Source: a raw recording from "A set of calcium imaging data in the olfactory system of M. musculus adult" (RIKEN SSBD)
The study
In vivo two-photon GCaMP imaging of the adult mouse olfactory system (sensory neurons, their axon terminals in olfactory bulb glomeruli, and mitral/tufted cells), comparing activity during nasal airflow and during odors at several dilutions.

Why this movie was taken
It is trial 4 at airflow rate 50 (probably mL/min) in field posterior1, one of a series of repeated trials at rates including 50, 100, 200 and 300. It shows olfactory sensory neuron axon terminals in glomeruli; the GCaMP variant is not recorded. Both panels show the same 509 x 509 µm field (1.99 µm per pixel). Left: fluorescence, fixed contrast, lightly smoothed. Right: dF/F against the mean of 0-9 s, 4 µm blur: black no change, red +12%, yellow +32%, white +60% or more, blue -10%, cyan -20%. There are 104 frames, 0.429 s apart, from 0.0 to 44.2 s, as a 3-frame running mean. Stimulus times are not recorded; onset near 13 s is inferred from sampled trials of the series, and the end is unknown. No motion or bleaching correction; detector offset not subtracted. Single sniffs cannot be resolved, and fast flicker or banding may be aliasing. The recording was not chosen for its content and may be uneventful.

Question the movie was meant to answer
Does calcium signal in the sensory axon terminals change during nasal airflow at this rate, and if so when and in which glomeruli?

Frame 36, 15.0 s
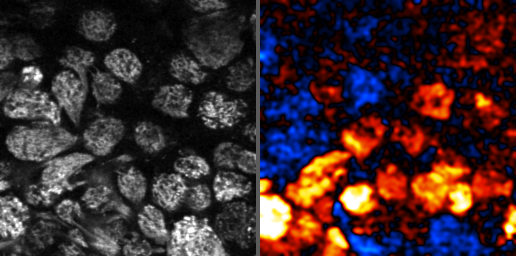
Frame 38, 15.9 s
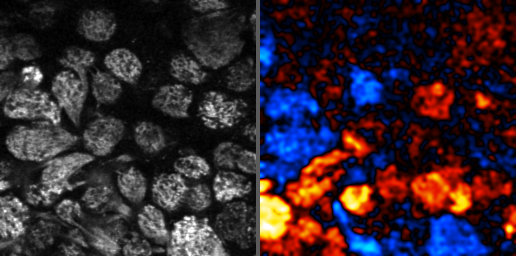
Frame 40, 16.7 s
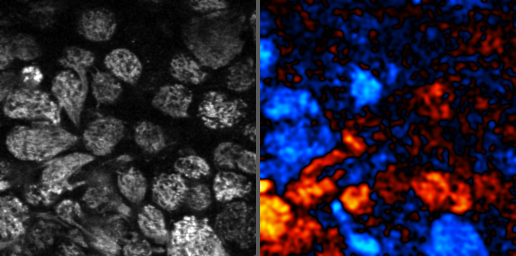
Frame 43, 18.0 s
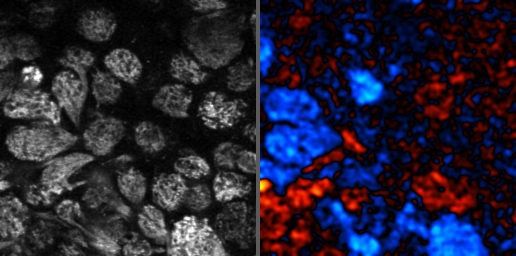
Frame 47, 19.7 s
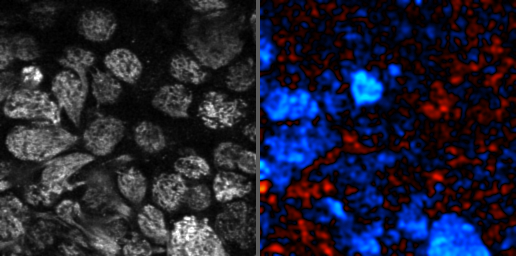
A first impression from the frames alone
Sustained, outline-filling calcium decreases in a separate set of glomeruli during inferred airflow. The frames show these glomeruli falling about 10-17% below baseline from about 15 s, after excitation began elsewhere at 13.3 s, and staying low after the excitation had gone. The dips fill glomerular outlines with stable texture, several nearby upper glomeruli stay near rest, and the notes report the same map in other trials at this rate. A fall in terminal calcium needs a tonic level to fall from, so these receptor types may fire at rest and be reduced by airflow. Presynaptic inhibition (GABA-B or D2 receptors on terminals) is the main circuit alternative, but these glomeruli show no prior excitation of their own, so it would have to cross between glomeruli. The mechanism is inference.

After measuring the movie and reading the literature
Airflow dims some smell-input glomeruli while exciting others
When air began to flow through one mouse's nose, a fixed set of smell-nerve relay stations lost roughly a tenth to a quarter of its calcium signal while others lit up, and four of the five dimming spots measured did so in all six trials examined; the cause is untested.

No trial without airflow, inert marker, drug or nasal recording is available, so cause cannot be tested here; what follows separates a firm observation from an open mechanism.

Many sensory-terminal glomeruli brighten at airflow onset in this field, but a fixed set dims. Of five dipping regions measured, four (round, blocky, bright lower, left edge) are below -5% in 6 of 6 trials after control correction; the large elongated one is in 4 of 6. In the main movie the gray panel gives falls of 9-24%, against 1.5-4% in three controls. Size depends on black level: with an offset of 30 gray levels it is 7-16%, so the first reader's 10-17% stands for three regions and my draft's objection is withdrawn.

The loss fills outlines: it goes from about -24% to -2% within about 13 µm, and texture is preserved. In-plane drift is negligible. Running averages could blur onset but not produce this. Axial focus was not measured, and 50_3 contains a separate field-wide fall. The elongated region is only briefly low at rate 50, so 'sustained' does not fit it.

Timing favours a stimulus-following effect in the round glomerulus. In 3 of 3 rate-50 trials, excitation in E1 is half gone by 16.7 s, yet the round glomerulus half-recovers at 26-28 s, shortly after the flow end inferred from high-rate trials (23.7 s). Its mean depth moves only from about -24 to -27% while excitation grows more than fourfold. This suits reduced resting activity in the nose.

Against that reading, depth in the blocky, elongated and bright glomeruli correlates with excitation across the six trials (r -0.88 to -0.91, p 0.012-0.021), and even the round one leans that way (r -0.62, p 0.19). Flow rate rises with excitation, so this cannot separate nose from bulb, but it keeps presynaptic inhibition (circuitry in PMC7304284) a close rival. Some excited glomeruli also undershoot baseline at rate 50. Washout of ambient odour by flowing air is also possible. All three need a tonic calcium level; that it reflects spiking is inference.

The likely source, Iwata et al. 2017, was not read and may show these dips (a check has no paper). The nearest paper I opened, PMC13116878, describes uneven basal glomerular activity, dependence on airflow and graded decreases to odours. A 2020 paper whose title reports widespread inhibition in these neurons could not be read. What I did not find in print is a sustained fall at airflow onset in a fixed subset of sensory-terminal glomeruli. It is a repeatable observation in one field of one presumed mouse, a new case of a known kind, with mechanism open.

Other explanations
1. Presynaptic inhibition from excited glomeruli through GABA-B or D2 receptors (about 38%). For: depth correlates with excitation in D2, D3, D4; D3's early recovery; known circuitry (PMC7304284). Against: D1 barely scales and outlasts E1 excitation by 9-11 s in 3/3 rate-50 trials; D1's touching neighbour is spared; no relation with distance to the nearest excited glomerulus (Spearman -0.13 and -0.25, p 0.6 and 0.3, n=17; weak, segmentation incomplete). Also needs a tonic calcium level. Could act in D2-D4 while D1 is nasal.

2. Odour washout (a sub-case of the favoured reading, perhaps a third of it). For: D1 near-maximal at the lowest rate. Against: PMC13116878 reports only a small ambient-odour contribution in awake mice. Not testable here.

3. Blood volume, absorption or focus (about 10%). For: axial focus was not measured; 50_3 has a field-wide fall (controls -7 to -10%); control C1 also gave a non-ideal texture fit (slope 0.85). Against: sharp borders, preserved texture, opposite signs side by side, fixed repeated set.

4. Bleaching or display scaling as the cause (about 2%). Scaling changes the size but not the existence. 

5. Post-excitation undershoot: real in E1, E2 and the teardrop at rate 50 (-9 to -10%), so sub-baseline signal is not unique to the unexcited set. D1 shows no clear prior rise; +3% in D2 and D3 at 13.3-14 s is within noise.

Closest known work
Nearest opened: PMC13116878. Same: uneven basal glomerular activity, partly from sensory-neuron spiking and nasal airflow, allowing graded decreases ('Inhibited-glomeruli', for odours); it also summarises earlier work with airflow responses in about 50% of glomeruli. Differs: blocking a nostril lowers activity, whereas here starting flow lowers a subset; its indicator also labelled bulb neurons. Left as new: a sustained fall at airflow onset in a fixed subset of sensory-terminal glomeruli, counted over six trials of one field.
Inagaki et al. 2020, Cell Rep 31:107814 (not opened; known by title through): inhibition in mouse olfactory sensory neurons in vivo, apparently same lab. Could remove much of the novelty.
PMC7335155 (opened): odour antagonism at terminals and somata; names GABA-B/D2 suppression and images the nose to exclude circuits. Mixtures, not airflow.
PMC6597857 (opened): clean-air inhalation suppresses some tufted and mitral cells; bulb output, not input.
PMC7378796 (opened): sniff-locked sensory terminals; no sustained airflow dip in passages read.
PMC7304284 (opened): presynaptic inhibition circuitry.
PMC9352350 (opened) and PMC7073388 (opened; negative values set to zero in its images): nothing on airflow dips in passages read.
Could not be opened: PMC7444328, PMC4299258, PMC8260259, PMC3727041.

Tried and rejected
In-plane drift, duplicates and saturation: rejected. Field-wide brightness change: real in 50_3, removed with controls. Haze or focus blur: unlikely for D1 and D2; D3, D4 and even control C1 give imperfect fits, and axial focus is not measured. Display black level: changes dip size by up to half (D5) but does not remove any dip; my draft's correction of the reader's 10-17% is withdrawn. Distance-graded inhibition: no relation, weak. Independence from excitation: failed for D2, D3 and D4, so kept only for D1 with caution. Dark gaps as background: too dim and noisy. Automatic segmentation merged D3 with an excited neighbour; its counts (3-8 of 30 segments below -10%) are uncorrected for controls and rough, and one dipping segment in 50_3 had also been excited.

Raw-data processing: projection and excerpting are not involved (single plane, full recording). The 3-frame running mean smooths over about 1.3 s and can blur onsets, but cannot make a dip lasting 10 s or confine it to an outline. Undo-gamma and 8-bit contrast limit the absolute percentages.

